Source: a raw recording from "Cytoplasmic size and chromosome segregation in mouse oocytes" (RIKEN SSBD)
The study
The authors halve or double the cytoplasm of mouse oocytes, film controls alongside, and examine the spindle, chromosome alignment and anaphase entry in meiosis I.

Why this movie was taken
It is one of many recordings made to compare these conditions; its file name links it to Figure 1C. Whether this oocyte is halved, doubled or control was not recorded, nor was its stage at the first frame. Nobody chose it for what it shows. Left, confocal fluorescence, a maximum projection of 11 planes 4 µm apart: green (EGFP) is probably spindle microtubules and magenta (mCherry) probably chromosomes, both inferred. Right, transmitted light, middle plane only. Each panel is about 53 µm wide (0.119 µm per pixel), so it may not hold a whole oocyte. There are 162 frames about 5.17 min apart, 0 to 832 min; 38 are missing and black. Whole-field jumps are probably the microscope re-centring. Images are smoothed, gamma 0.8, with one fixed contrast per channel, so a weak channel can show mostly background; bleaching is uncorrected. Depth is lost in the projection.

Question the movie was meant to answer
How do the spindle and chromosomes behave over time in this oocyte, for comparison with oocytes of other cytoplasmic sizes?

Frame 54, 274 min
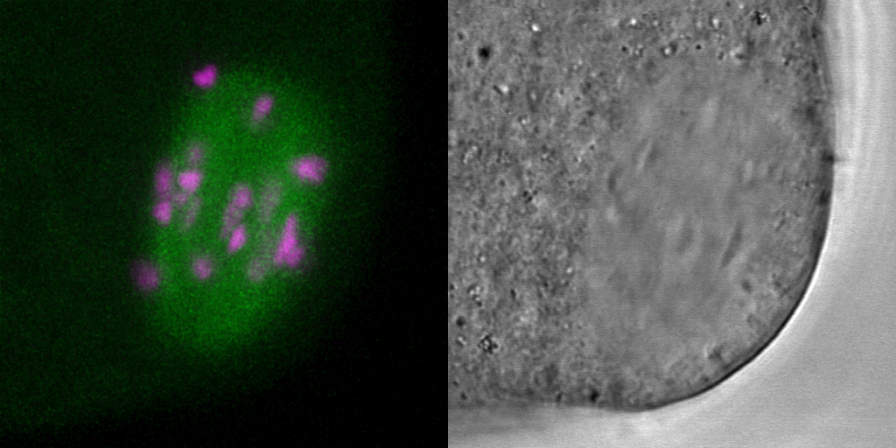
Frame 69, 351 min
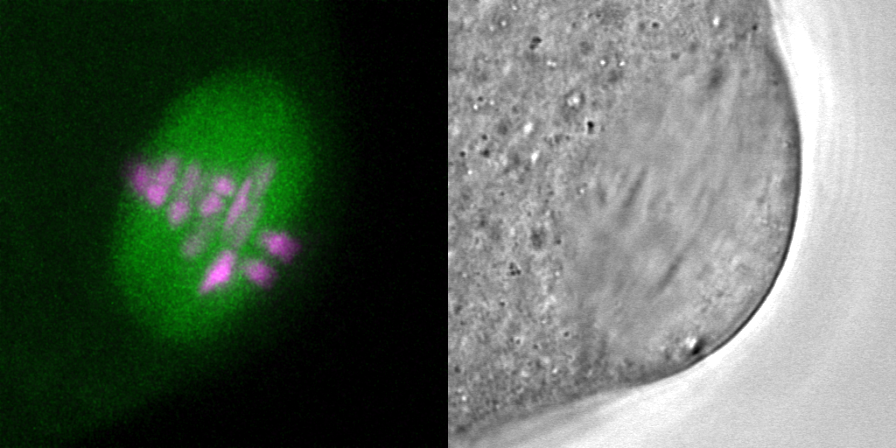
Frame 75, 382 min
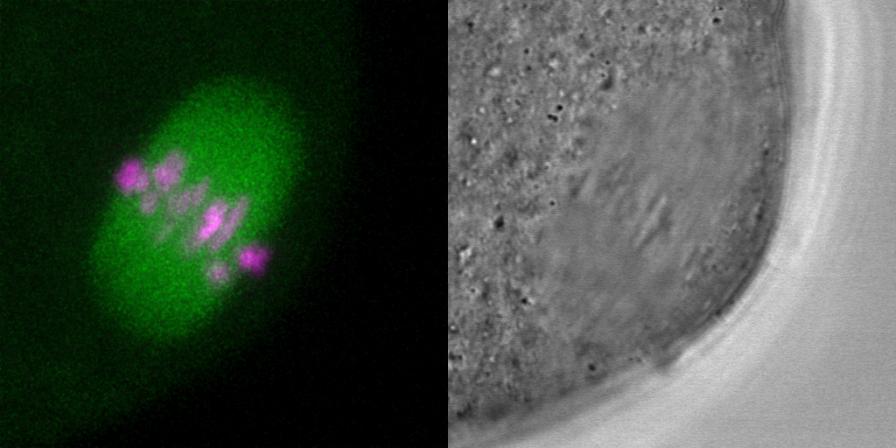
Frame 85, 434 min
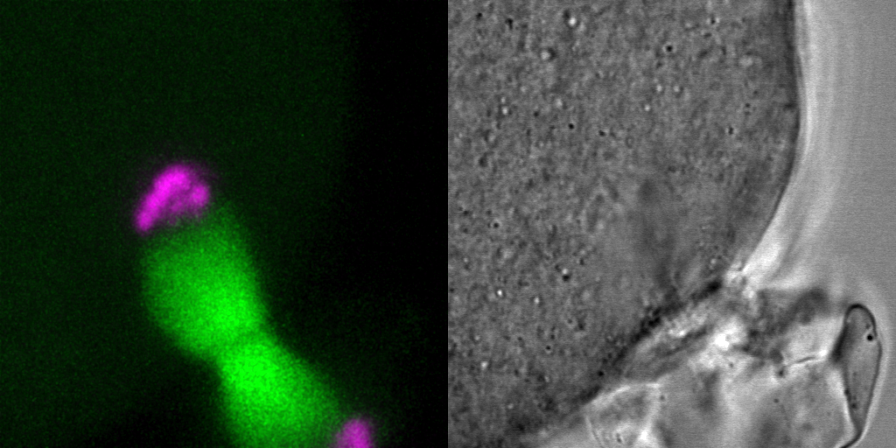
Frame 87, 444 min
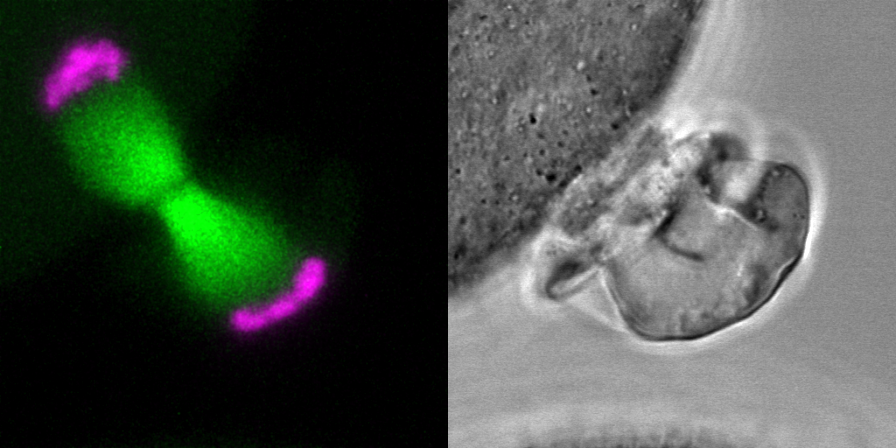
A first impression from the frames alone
The late-aligning bivalents recur at one flank, so they may be the same stuck bivalents rather than random oscillators. SEEN: at 305 min one compact, round chromosome body lies at the cortex-facing flank, toward one pole. At 351, 357 and 382 min one or two similar bodies lie at almost the same place, while bivalents inside the barrel are drawn out along the axis. My notes read the uneven alignment as oscillation or attachment correction. A fixed location and compact shape would fit better with bivalents held at the spindle edge under low tension. KNOWN: oocyte bivalents stretch when their homologous kinetochores are pulled oppositely, and the mouse oocyte checkpoint responds weakly to a few misaligned bivalents (PMC3898714). INFERENCE: fewer microtubules at the barrel edge, or an influence of the close cortex, could slow biorientation there. Identity between frames is not proven, and compact bodies could be stretched bivalents seen end-on.

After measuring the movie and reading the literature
Round chromosome pairs on both spindle edges
In this one dividing mouse egg cell, chromosome pairs at both edges of the spindle looked shorter and rounder than those inside, so the edge near the cell surface was not special, and a stricter test did not find the same difference in the other egg cells filmed.

What failed comes first. The near-cortex flank is not special, the edge-centre difference did not repeat in the other oocytes by the fair test, and attachment could not be tested because there are no kinetochore markers or z-planes.

In meiosis I each pair of homologous chromosomes, a bivalent, is pulled toward both poles and stretches. The first reader saw round bodies recurring at the cortex-facing flank and suggested the same bivalents were stuck there.

The bodies are real. In spindle coordinates a compact body about 3 µm long lies 9 µm out on the cortex side from 295 to 321 min, and two lie there from 352 to 383 min. Small steps make the outer one probably one bivalent within each run, but black and blurred frames separate the runs. The outer body nears the equator by 315-321 min; only the second, 5-7 µm toward the polar-body pole, is clearly misaligned. It is no longer separate there by 388 min, and flank signal rises about one and a half times, which suggests that it joined the outer body (inference). Anaphase begins between 398 and 408 min and both sets separate.

Location: the interior flank holds equally compact rim bodies, 1.4 per frame against 1.3. Off-line rim bodies number 3 of 21 on the cortex side and 2 of 23 on the interior.

Is the edge itself different? Raw lengths say so in all four movies, but simulated plates of identical round bodies, projected the same way, also measure longer inside. Counting only isolated bodies removes that bias. In this oocyte a difference remains: axial-to-lateral ratio 1.37 for 32 inner and 0.91 for 23 rim measurements, repeated bodies included. In the other movies it does not: one shows none (1.05 against 1.17), one is reversed (0.92 against 1.29) and one has too few isolated bodies. So the claim is about one oocyte of unknown cytoplasmic size, and projection could explain much of the raw contrast.

The best reading is that bivalents at the outer equator of this spindle, on both flanks, were less stretched than those inside. Why is untested. The nearest paper opened, PMC12457643, from the same laboratory, reports that bivalents moving inside stretch earlier than those outside, and that outer ones fail to stretch when the motor KIF11 is halved; it offers denser inner microtubules as one cause, the first reader's own suggestion. Its controls show no inner/outer difference by metaphase, a partial mismatch. The source abstract treats biorientation and misalignment in general; its full text was not available.

Nothing new is established. An effect of the adjacent cortex would be new, but this movie does not support it. Tracking kinetochores through the original planes with cortex distance as a variable would test it.

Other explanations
1) Projection and crowding, inner bodies merging into streaks. For: simulated identical round bodies reproduce rim 2.9-3.2 against inner 4.2-4.8 µm raw FWHM; the isolated test fails to repeat in other movies. Against: the main movie's inner FWHM is larger (6.43), single inner rods are visible, and the isolated difference remains. About 30% that it is most of the effect here; likely for the raw FWHM in the other movies.
2) Rim bivalents stretched in depth. Their axis would have to lie across the spindle axis; not excluded without z-planes. About 8%.
3) A special influence of the near cortex. For: 3/15 off-line cortex rim bodies against 0/11 in frames 66-78, probably one body. Against: both rims hold compact bodies at equal rate and 0 of 3 other movies show a cortex excess. About 5%.
4) Different bivalents visiting in turn. Possible across frames 64-68 and after 383 min, when flank signal rises from about 2.3 to 3.3-3.6 bivalent-equivalents, suiting a second body joining better than one stretching. About 35% that more than one is involved; compatible with the best explanation.
5) Larger chromosomes staying outside: suggested only by a title (Takenouchi 2024, not opened); not testable.
Rivals overlap, so the figures need not sum to 100.

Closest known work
PMC12457643 (Mishina 2025, EMBO Rep; passages opened), nearest: same lab, mouse oocyte meiosis I. States that bivalents moving to the inner equator stretch earlier than those left in the outer region (citing Takenouchi 2024), and that Kif11-haploinsufficient oocytes stretch inner but not outer bivalents, with merotelic attachment favoured outside; suggests denser inner microtubules or weaker outer pulling. Same: compact outside, stretched inside. Differs: kinetochores measured in 3D; no cortex-facing flank in the passages read; its control oocytes show no inner/outer difference by metaphase, whereas here compact rim bodies are seen up to 15-25 min before anaphase. Left as new: nothing established.
Takenouchi 2024 Science 385:eadn5529: not opened (searches 26, 27, 30); known only through PMC12457643.
PMC3898714 (passages opened): weak checkpoint response to a few misaligned bivalents.
PMC6063951 (passages opened): tension and tubulin differ between cortical and central sides of the spindle; the measurement is across the two homologues, not between flanks.

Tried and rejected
Raw axial FWHM as evidence of repetition: withdrawn, because simulated plates of 20 identical round bodies also give longer inner than rim values. Watershed shape: main 4.03 inner against 3.11/3.17 rim (cortex/interior); L2 3.79 against 3.22/3.28; L33 reversed, 3.36 against 4.39/3.85; L37 6.04 against 3.20/3.43 but merged to 3-9 bodies per frame. Positive control: simulated all-stretched bodies measured about 6 µm at the rim, so the measure can see stretching there. Integrated intensity in frames 76-78: not clipped, but gamma, focus and max projection make it suggestive only. Cortex side, set by green cytoplasm, is ambiguous in most of L37 and part of L2. Spliced frames or display scaling do not explain the bodies. Kinetochore or Mad2 markers and z-planes: not available, so attachment and 3D tracking were not tested.

